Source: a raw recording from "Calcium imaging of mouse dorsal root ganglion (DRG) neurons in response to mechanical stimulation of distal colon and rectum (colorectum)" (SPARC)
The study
The authors image dorsal root ganglia (DRG) kept connected to the mouse colorectum ex vivo, to characterize how colorectal sensory neurons respond to chemical stimuli (acidic hypertonic solution, inflammatory soup) and where those neurons lie. Mechanical stimuli, distension and mucosal shear, are given first.

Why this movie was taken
It is one of many recordings across ganglia, mice and stimuli, and was not chosen for what it shows. It films the T13 DRG of a female mouse, 18.2 weeks, saline group. VGLUT2-Cre crossed with Ai95D puts the calcium sensor GCaMP6f (brighter when calcium rises) in VGLUT2 sensory neurons; only a small share of a ganglion's neurons serve the colon. The stimulus, read from the file name, is probably graded colorectal distension (15 to 60 mmHg); onset times are not recorded. Widefield; 175 frames over about 35 s, one kept in 12, so brief events can be missed. Scale not recorded. Top: fluorescence as deposited, reduced in size. Bottom: the same field aligned, showing each spot's rise over baseline relative to its surroundings (black none, white 4%), lightly smoothed. It hides field-wide changes; focus shifts, movement or debris can light it up, and rings or crescents are probably dust.

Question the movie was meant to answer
Does calcium change in any neurons of this ganglion during the stimulus, and if so, where and when?

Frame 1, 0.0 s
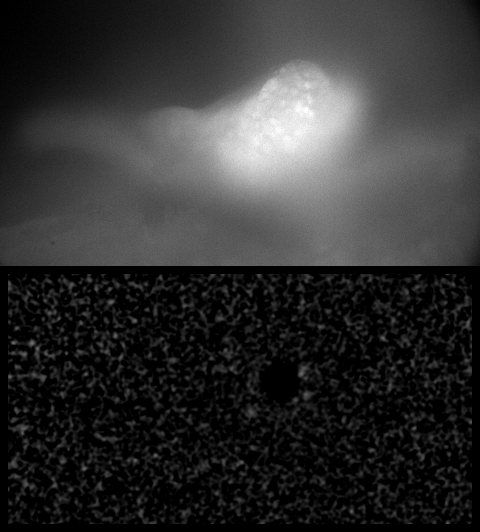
The ganglion holds the cell bodies of pseudounipolar sensory neurons. Each has one axon that splits, with one branch running to the periphery and the other to the spinal cord. At T13, a minority reach the colorectum, mostly through the lumbar splanchnic nerves in mice. Colorectal distension normally stretches their endings in the gut wall and opens mechanically gated channels. The resulting spikes travel to the ganglion, and those that invade the cell body open voltage-gated calcium channels, so GCaMP6f there reports firing at a distance. If the stimulus is graded distension, low-threshold afferents should respond early and high-threshold ones only at higher pressures.

At the start, packed round somata glow at different strengths in the ganglion's exposed dome, while deeper cells and the adjoining nerve or root blur together. This steady glow reflects sensor expression, depth and resting calcium, so the brightest cells are not necessarily active. No soma stands out as a clear transient: the relative-change map is mostly noise, with faint spots beside a dark patch within the ganglion. That patch is a real but smooth, round dimming of about 3% that covers many somata and ignores their outlines, so a shadow or unsettled light is likelier than low calcium in those cells. The ganglion therefore looks largely quiet, although field-wide changes are hidden.

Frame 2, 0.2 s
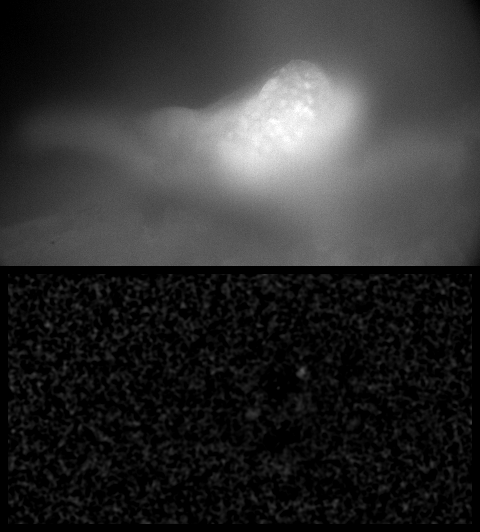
The neurons still show no clear calcium transient. The dark patch inside the ganglion has almost vanished within 0.2 s, leaving only a fainter shadow on the side away from the dome. A calcium change in so many neighbouring somata at once, with a smooth outline that ignores cell borders, is very unlikely, because T13 neurons supplying the colon are few. Light settling at the start of recording, or something out of focus passing through it, fits better, so the patch says nothing about which cells may respond.

Two faint spots remain in about the same places, one over the brightest group of somata and a weaker one among cells deeper in the ganglion. Their persistence could mean slightly raised resting calcium, perhaps the tail of earlier firing, since GCaMP6f signals in cell bodies usually fade over hundreds of milliseconds or longer. Small shifts of bright cells would look similar. Neither spot has grown, so there is no sign yet of a response to distension.

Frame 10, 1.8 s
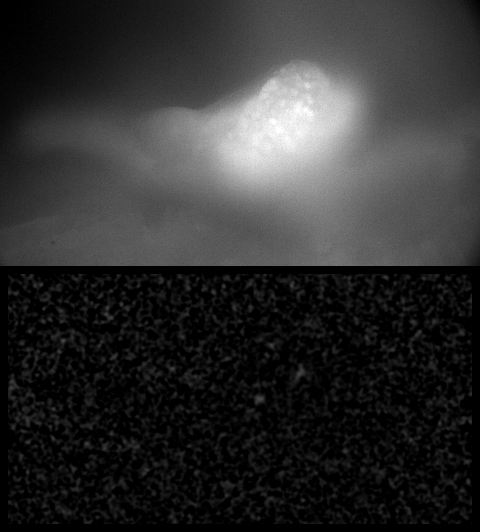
The ganglion still shows no convincing response to distension, but one small candidate appears. From about 1.0 s a soma-sized spot rises among the deeper cells beside the exposed dome and is still there at 1.8 s. It lies a cell or two away from the weak spot noted at 0.2 s, which has faded, so it is probably a different neuron.

The rise is only about 1%, barely above the noise. In widefield, steady glow from cells above and below dilutes a single soma's signal, so a few spikes reaching that cell body could look this weak. A slight shift of a bright cell could too. A calcium transient should decay smoothly in place.

Over the brightest somata, the other spot strengthens slightly around 0.8–1.0 s, then weakens and smears by 1.8 s. That fluctuation fits movement at a high-contrast cell edge at least as well as firing, and weakens the idea of a decaying tail from earlier activity.

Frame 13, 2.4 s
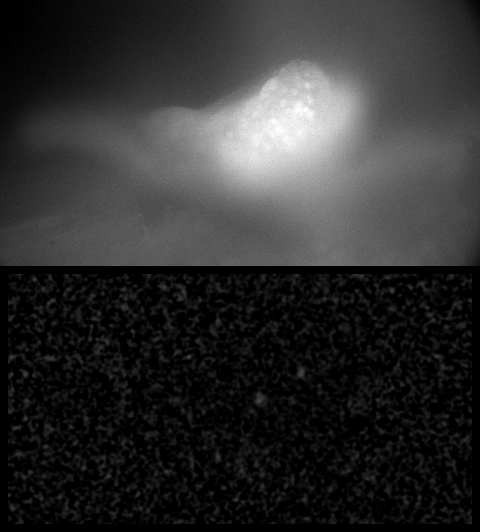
The ganglion stays almost entirely quiet, and no new neuron joins the two weak candidates. The one among the deeper cells holds its place and its rise of about 1% from 1.8 to 2.4 s, so it has now lasted about 1.4 s without clearly growing or decaying.

A few spikes should leave a GCaMP6f signal that falls noticeably over that time, so a single brief burst now looks less likely. Sustained low-rate firing, as in slowly adapting stretch-sensitive afferents during a held distension, could maintain such a plateau, but so could a small lasting change in focus or position. With no known stimulus onset, this signal cannot be tied to distension.

Over the brightest somata, the signal that had smeared by 1.8 s gathers back into a compact spot without strengthening, so the earlier weakening was not the start of a lasting decline. This fluctuation still fits slight tissue movement or noise better than a spike-driven transient.

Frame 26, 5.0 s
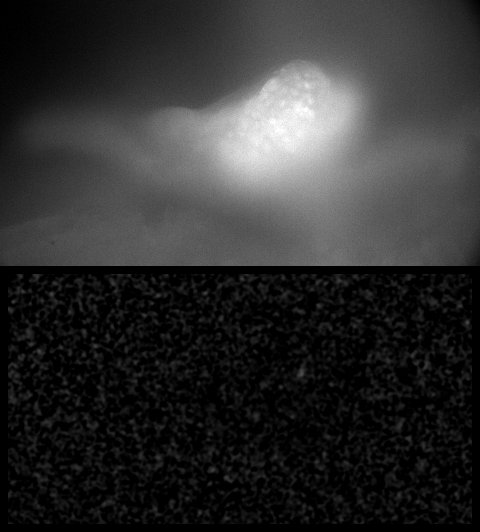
One neuron among the deeper cells now gives the most convincing calcium transient so far. Its signal strengthens in place from 2.4 s, peaks near 3.2 s at roughly 2%, then falls steadily, to about a third of its peak by 4.2 s and into the noise by 4.8 s. The two-step build-up, a plateau and then a second rise, suggests repeated spikes invading the soma, with calcium entering faster than pumps and buffers clear it. The fall over about a second and a half suggests firing then slowed or stopped, since calcium from a single brief burst would be cleared sooner. The steady plateau and lasting focus change suggested at 2.4 s now look unlikely, and the ganglion's sideways shifts are far too small to brighten this cell by 2%.

The spot over the brightest somata persists weakly through 5.0 s without following this time course, which also argues against a shared movement. No other neuron clearly joins in. The transient could be a colonic afferent answering distension or spontaneous firing; without stimulus timing, one event cannot separate them.

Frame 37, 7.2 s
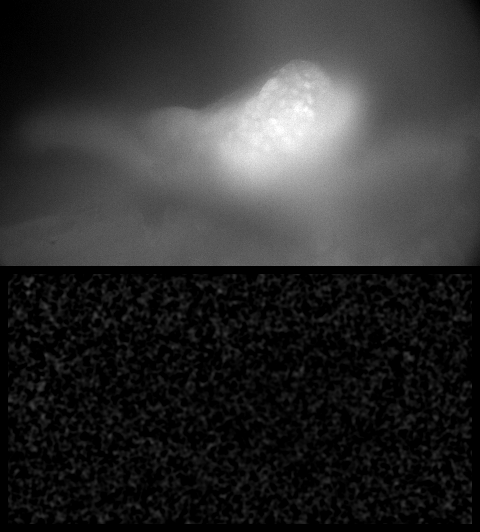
The ganglion returns to quiet: by 7.2 s no soma gives a clear transient, so the event that peaked near 3.2 s has not grown into sustained firing or spread to other neurons. If pressure were still rising, colonic afferents with higher thresholds might be recruited, but none is evident yet.

Among the deeper cells, a faint elongated patch strengthens at 5.4-6.0 s to about 0.5% and fades by 7.2 s. It lies where the weak deeper spot glowed at 0.2 s, about two cells from the neuron that peaked near 3.2 s, so it is not that neuron firing again. It rises slightly above the flicker and could be a brief, weak response of a cell lying out of focus, perhaps one whose calcium was already a little raised at the start.

Over the brightest somata, the weak signal tightens into a compact spot at 5.8-6.0 s, then falls from about 0.6 to 0.2% by 7.0 s. That drop is slow enough for GCaMP6f after a little firing, but no clear rise came before it, so slight movement or fading of a bright cell remains at least as likely.

The faint patches at 7.2 s lie outside the ganglion, where there are no somata to respond, so they give a measure of the noise.

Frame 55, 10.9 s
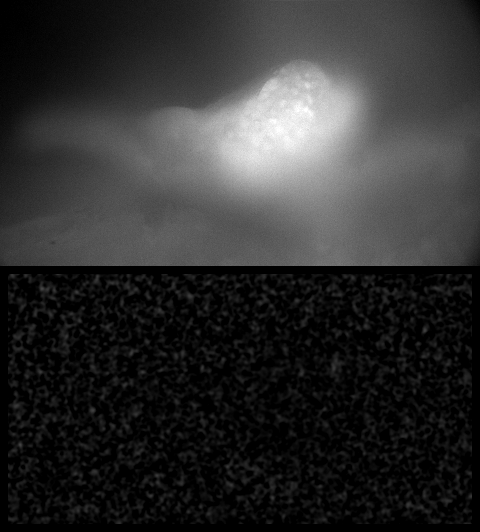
The ganglion stays mostly quiet from 7.2 to 10.9 s, and the deeper neuron that peaked near 3.2 s does not fire detectably again. A second transient of about 2%, lasting a second or more, should have stood out here, so its silence argues against sustained firing during a held or rising pressure. It could be a rapidly adapting afferent that answered a pressure change, as many splanchnic distension-sensitive afferents do [PMC6288476], or a neuron that fired spontaneously. Firing too sparse to raise somatic calcium above the noise also remains possible.

Over the brightest somata, the signal hovers at about 0.2-0.5% with no distinct event, continuing a slow decline from about 1% at the start. A gradual fade fits bleaching or slight drift of strongly labelled cells better than spikes. On the ganglion's blurred flank, a weak smudge builds from about 10.1 s to roughly 0.35% at 10.9 s. That only matches the largest flicker elsewhere in the ganglion, so it is a candidate for a newly active neuron but not yet evidence of one.

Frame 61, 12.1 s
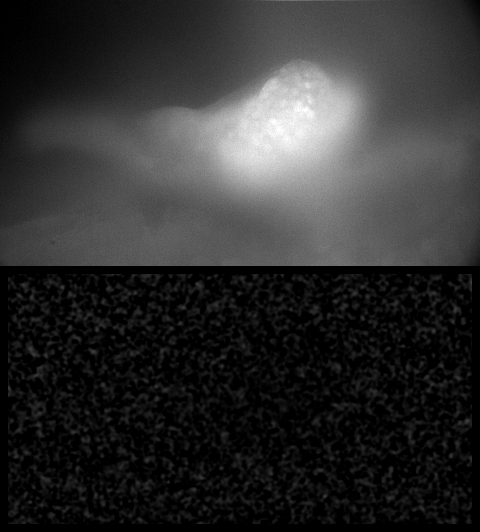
A second neuron is probably responding, this time on the ganglion's blurred flank beside the exposed dome. The smudge seen at 10.9 s grows into a rounded spot of about 0.6% at 11.1-11.3 s, then fades only slowly and is still near 0.4% at 12.1 s. It builds and begins to fade in place and outlasts the flicker, so it looks like a small calcium transient.

The spot is about one and a half times as wide as the neuron that peaked near 3.2 s and much weaker, as expected for an out-of-focus cell whose signal is spread and diluted by glow from its neighbours; a few cells acting together would look similar. Its slow fall suggests that spikes keep reaching the soma for a second or more, or that calcium is cleared slowly. The ganglion's shift is too small to produce it, though a slow change in the glow of the flank remains possible.

The first active neuron stays silent. If both events are real, the two cells fire separately, which fits afferents with different thresholds or spontaneous firing; without stimulus timing, neither can be tied to distension.

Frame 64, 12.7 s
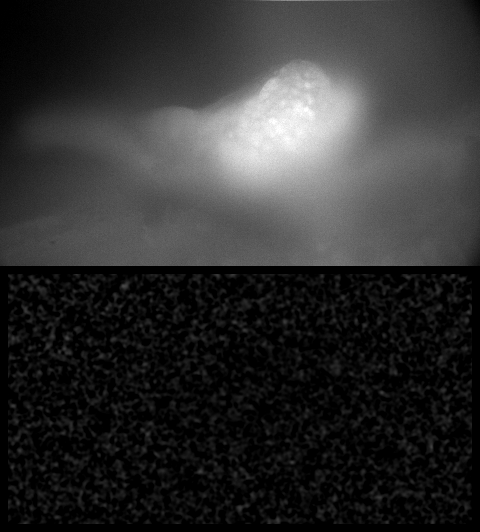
The candidate neuron on the ganglion's blurred flank keeps its calcium slightly raised. Its signal stays near 0.4% from 12.1 to 12.7 s, a shoulder on the slow fall of the rise that peaked at 11.3 s rather than a second event. Occasional further spikes reaching its soma could hold it there, as in irregular low-rate firing, and so could slow calcium clearance. Its position on out-of-focus tissue, where glow from many cells overlaps, still allows a drift in brightness. A transient should now finish decaying in place.

The deeper neuron that peaked near 3.2 s stays silent, and the brightest somata show no clear rise. The other specks lie mostly outside the ganglion and last only a frame or so, as expected of noise. Nothing here suggests that distension is recruiting a group of afferents.

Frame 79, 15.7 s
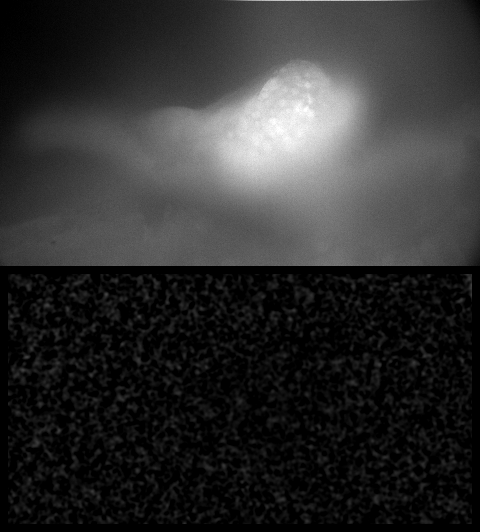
The flank neuron finishes its small transient, and the rest of the ganglion stays quiet from 12.7 to 15.7 s. Its signal falls from about 0.4% to 0.3% by 13.3 s and into the flicker by about 13.9 s, so the whole rise lasted nearly 4 s. Completing its decay in place strengthens the case for calcium in an out-of-focus cell. From about 14.5 s the same spot creeps up again to just under 0.3%, still within the flicker.

The deeper neuron that peaked near 3.2 s has now gone roughly 11 s without another detectable transient, which argues against regular bursting or strong sustained firing. The brightest somata show no new rise. The relative-change map is, if anything, less noisy over the bright ganglion than over the dim surroundings, so a repeat of that 2% transient should have been visible. Isolated spikes in deep cells, or a rise shared by the whole ganglion, could still be missed. If pressure is being stepped up here, it is not recruiting a detectable group of afferents.

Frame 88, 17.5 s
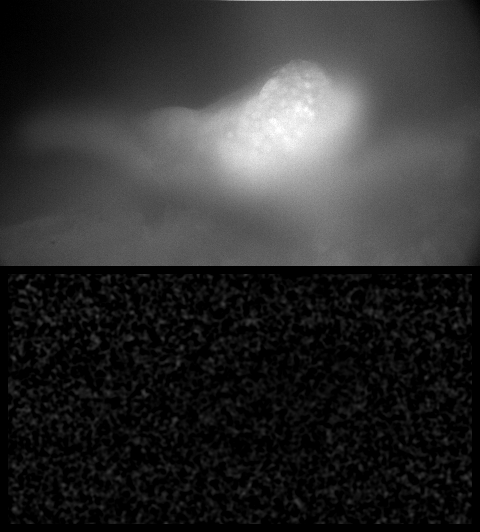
The ganglion stays quiet from 15.7 to 17.5 s apart from a weak second swell on the blurred flank. That site reaches about 0.3% near 16 s and sinks back by about 17 s, half the size of its rise at 11.3 s and no larger than the strongest flicker elsewhere in the ganglion. It could mean a few more spikes in the same out-of-focus cell, but it is too weak to count as an event. No soma in the dome or among the deeper cells rises and decays in place.

The deeper neuron has now been silent for about 14 s since its peak. At halfway through the recording, this leaves one fairly convincing transient and one weaker, slower one on the flank. That pattern fits sparse spontaneous firing or brief responses from one or two afferents better than progressive recruitment by rising pressure. Most of these VGLUT2 neurons probably serve skin, muscle or other viscera, so their silence would be expected even if the colon were being distended now.

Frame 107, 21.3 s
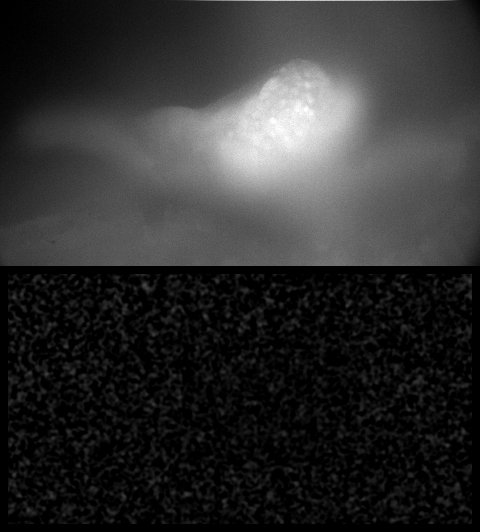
The ganglion stays quiet from 17.5 to 21.3 s: no soma in the dome, among the deeper cells or on the blurred flank shows a rise that builds and decays in place. The strongest flicker again lies over the dim tissue and bath beyond the ganglion, and it changes position from one frame to the next.

The deeper neuron has now been silent for about 18 s since its peak and the flank candidate for several seconds. In other work, pelvic stretch afferents keep firing while distension is held, but splanchnic ones, the kind expected at T13, adapt faster, and many splanchnic endings in the mesentery answer only briefly and at noxious pressures [PMC6288476]. Silence here therefore does not exclude a held pressure; it only means that no cell in view is firing strongly enough to be detected. The somata stay as sharp as before, so loss of focus does not explain the quiet.

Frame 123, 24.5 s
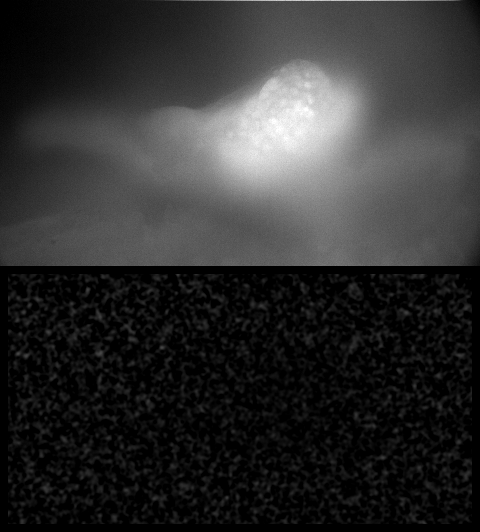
The ganglion stays quiet from 21.3 to 24.5 s: no soma shows a rise that builds and decays in place. The deeper neuron has now been silent for about 21 s since its peak, and the flank site shows no new rise. A faint, elongated smudge lies along the ganglion's blurred outer edge at 24.5 s, but a similar one appears in the cell-free bath nearby. Neither has a build-up before it, so this is not yet evidence of a neuron firing.

The somata in the dome keep their sharpness, and the ganglion moves by less than about a tenth of a cell diameter. Gut distension could tug on the attached nerve and move the ganglion, but so could bath flow, so such a small motion cannot serve as a stimulus marker. With focus steady, continued silence in these superficial cells is informative, although sparse firing in deeper ones could still escape detection.

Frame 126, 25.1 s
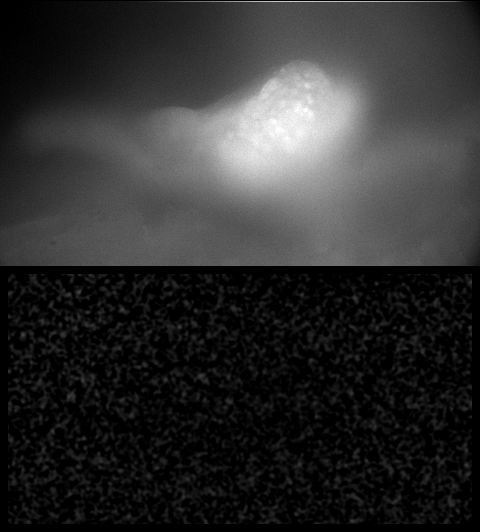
The ganglion stays quiet from 24.5 to 25.1 s, with no soma among the deeper cells or on the blurred flank rising above the flicker. The elongated smudge along its outer edge is already gone by 24.7 s. A GCaMP6f transient in a cell body would normally take longer than 0.2 s to fade that completely, so the smudge was most likely noise rather than a neuron firing.

A faint speck at the dome's edge at 24.7-24.9 s coincides with a sideways step of the whole ganglion by about a tenth of a cell diameter, so movement at that edge explains it better than calcium. The step itself may come from frame realignment in the deposited file rather than from the tissue. The early neuron and the flank candidate remain silent. Over such a short interval this adds little, except that there is still no sign of distension recruiting a group of afferents.

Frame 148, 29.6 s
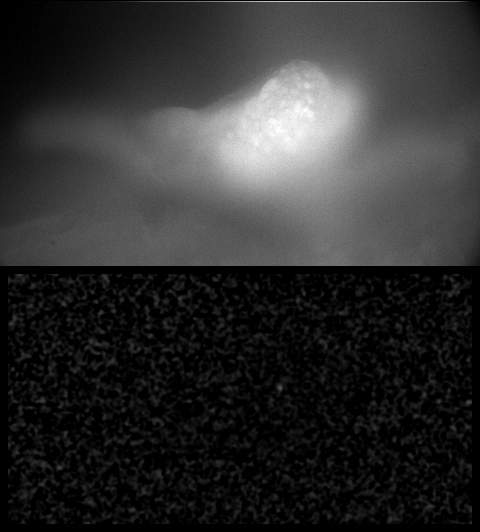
A neuron among the bright somata below the dome's tip is slowly raising its calcium after a long quiet stretch. Its signal creeps up from about 27 s, can be picked out from 28.4 s at about 0.5%, and reaches roughly 0.9% at 29.6 s. A short burst of spikes would give GCaMP6f a rise of a fraction of a second, so this ramp over more than two seconds fits gradually increasing low-rate firing or slow calcium entry better. It stands out because flicker over the bright ganglion is low.

It lies about three cell widths from the neuron that peaked near 3.2 s, so it is a different cell. Its spot is little more than half as wide, so this cell is probably smaller or closer to focus. The ganglion's sideways shifts would change the signal here by only about 0.2%, so movement does not explain the ramp, although a true transient should still decay in place. No second neuron clearly joins yet, so group recruitment by distension remains unsupported.

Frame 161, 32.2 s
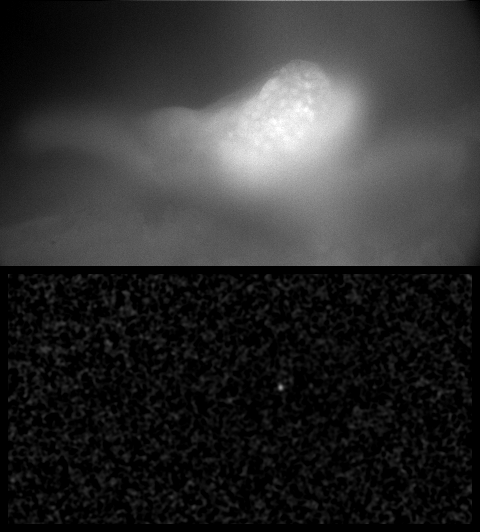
The neuron below the dome's tip keeps raising its calcium and is now probably firing repeatedly. Its signal climbs in place without a pause from about 0.9% at 29.6 s to a peak of 2% or slightly more at 31.4-31.6 s, then starts to ease and remains well above the flicker at 32.2 s. A single brief burst should have decayed by now, so spikes probably kept invading this soma, with calcium entering faster than it was cleared until about 31.5 s. In a similar preparation, GCaMP6f in these cell bodies follows single spikes at 1 Hz [PMC6513768], so the smooth climb suggests firing that quickened gradually, or a slow calcium rise not driven by spikes.

A fainter patch about a cell away rises with it from about 30.6 s to roughly 0.7% at 31.4 s and falls by 31.8 s. It does not join onto the main spot, so a weak neighbour is likelier than scattered glow. Other bright somata stay flat, and shifts of the tissue are far too small to cause the main signal.

Sustained activity in one cell would suit a high-threshold colonic afferent late in graded distension, but also spontaneous firing. No wider group joins in.

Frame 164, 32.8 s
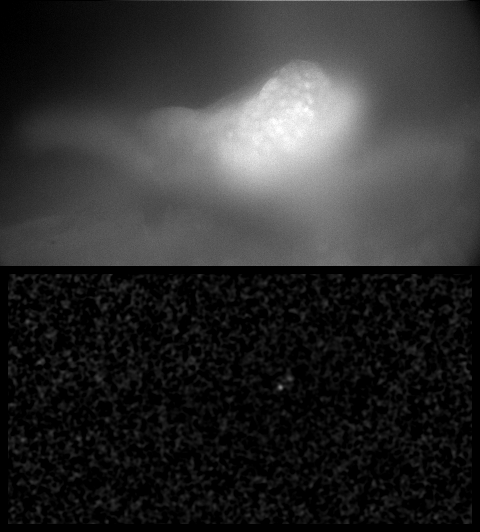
The neuron that began its rise near 27 s keeps its calcium raised but is slowly losing it, so its firing has probably slowed. Its signal stays compact and in place and eases from about 1.75 to 1.5% between 32.2 and 32.8 s, much more slowly than the early neuron recovered after 3.2 s. Continued low-rate spiking, or slow clearance, would hold it up.

The fainter neighbour about a cell away returns at the same site it occupied at 31.0-31.4 s, climbing from 0.3 to nearly 0.9% by 32.8 s. A second rise at one fixed place suggests a separate neuron that fires intermittently. The somata keep their sharpness as it appears, so a focus shift is not a good explanation, but its course over the next second must show whether it builds and decays. The rest of the ganglion stays quiet.

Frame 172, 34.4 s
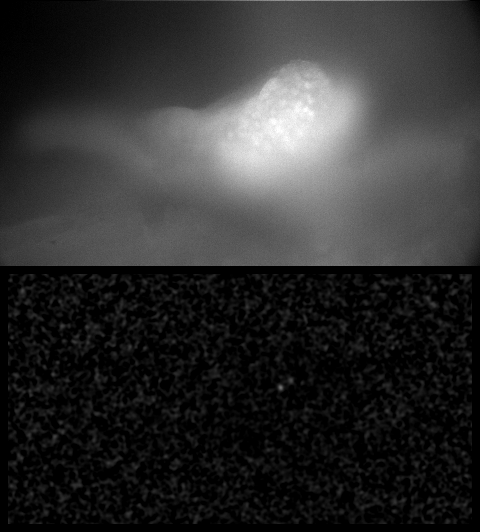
A second neuron, about a cell away from the one active since about 27 s, now probably joins it. Its signal peaks near 33.2 s at about 1.4%, stays nearly as high until 34.0 s, where it slightly exceeds its neighbour, then drops to about half by 34.4 s. This build-up and fall in place supports the second responder suspected at 32.8 s, probably from a run of spikes reaching its soma for about a second.

The first neuron dims slowly until 34.0 s, as if its firing were slowing while calcium is pumped out, then edges up again. One cell rises and holds while the other falls, which a shared shift cannot produce, and measured shifts are too small for either signal.

Two colonic afferents could be answering a late, higher pressure. Neighbouring DRG neurons can also excite each other, and neuron-to-neuron coupling increases after colitis, but it was found in under 1% of control neurons [PMC4602093], so coupling is a weak alternative in this saline mouse. No wider group joins in, and without stimulus timing, distension remains an unproven cause.

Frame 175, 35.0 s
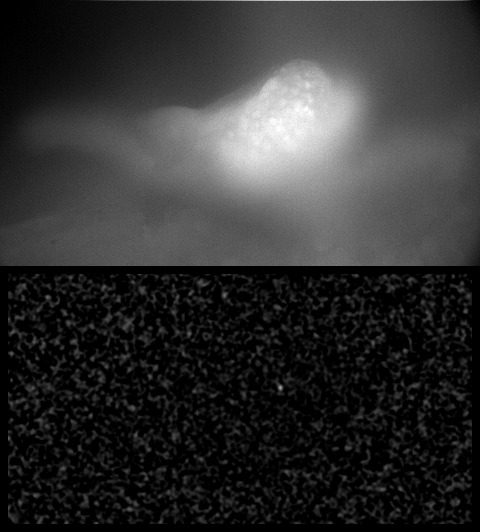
One of the two neighbouring neurons is recovering while the other raises its calcium again as the recording ends. The cell that peaked near 33.2 s falls to about 0.5% by 34.8 s, a third of its peak and close to its level before that rise, as expected when spikes slow or stop and calcium is cleared. The other stays compact and in place and climbs from about 1.1% at 34.0 s to 1.5% at 35.0 s, so calcium is probably still entering it; its decay is not recorded. Their opposite courses favour two cells over one shared shift.

Flicker rises everywhere at 35.0 s, even over the bath, so it is not neural. Noise was equally high in the first frame, as expected where the map's smoothing in time runs short at both ends.

Overall, a few neurons probably changed calcium: one near 3 s, an out-of-focus one on the flank from about 10 to 14 s, and two neighbours from about 27 s onward. Late responses suit high-threshold afferents, but distension remains unproven.

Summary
The T13 ganglion houses sensory cell bodies whose distant nerve endings, a few of them in the colon, send spikes past or into the soma. Spikes that invade it admit calcium, which GCaMP6f reports. The ganglion was mostly quiet for 35 s, with a few weak, local changes. One neuron rose from about 0.8 s, peaked near 3.2 s at roughly 2% and faded by 4.8 s, as expected if a run of spikes ended and calcium was cleared. A broader, weaker rise on the blurred flank, probably an out-of-focus cell, began near 10 s, peaked at 11.3 s at about 0.6% and faded by about 13.9 s. No clear transient followed until a neuron among the bright somata below the dome's tip ramped up from about 27 s to a peak of 2% or slightly more near 31.5 s. It eased until 34.0 s, then rose again as the recording ended. A neighbour about a cell away rose weakly at 31.4 s, peaked at about 1.4% near 33.2 s and had mostly recovered by 34.8 s. The brightest somata only dimmed slowly throughout, which fits bleaching or drift.

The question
Yes for calcium, probably, but not for its cause. Calcium probably changed in one neuron at 0.8-4.8 s, in two neighbours among the bright somata from about 27 s to the end, and, less surely, in an out-of-focus cell on the flank at 10-14 s. The map at 2.8 s shows the early cell, and at 33.0 s both late cells; 7.2 and 21.3 s show the quiet ganglion. Sideways movement could change these signals by only a few tenths of a percent, so it does not explain the 1.4-2% rises. The early cell and both late cells also brighten at the same places in other recordings of this ganglion, which supports real cells. The recurrences do not single out distension: the first late cell rises and stays raised from about 25 s in another probable distension recording but also drifts slowly during mucosal shear, while the early cell and the neighbour brighten during shear. Without onset times, the movie cannot show whether distension caused any event. Field-wide changes, brief events and weak signals in deep cells could be missed.

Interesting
1. Two neighbouring neurons were active together late, with different time courses. They could be colonic afferents with similar thresholds or independently active cells. Coupling between neurons is a weaker idea, because it was found in under 1% of control DRG neurons and rose only after colitis in other work [PMC4602093]. Confidence is fairly high that there are two cells and low for coupling. Colonic retrograde tracing and repeated distension with and without a gap-junction blocker would help separate these.

2. One late signal climbed smoothly for about 4 s and stayed raised. In a similar preparation, GCaMP6f in DRG somata follows single spikes, and transients were counted when the signal rose 3% within 200 ms [PMC6513768]; this ramp is far slower and smaller. It may reflect firing that quickened gradually, or slow calcium entry or clearance without much spiking. Its slow drifts during shear favour the latter a little. Confidence is low to moderate. Longer recordings with a calcium-insensitive reference dye, paired with recording of the neuron's spikes, would distinguish them.

3. The early neuron fired once and then stayed silent for about 30 s; it lies about three cell widths from the late pair, so it is not one of them. It could be a rapidly adapting afferent, a common type in splanchnic pathways [PMC6288476], or a spontaneously active cell. It also brightened briefly in a shear recording, which would suit an afferent answering both stimuli or simple spontaneous firing. Confidence is high in the transient and low in its cause. Unstimulated recordings and time-stamped pressure steps would test this.

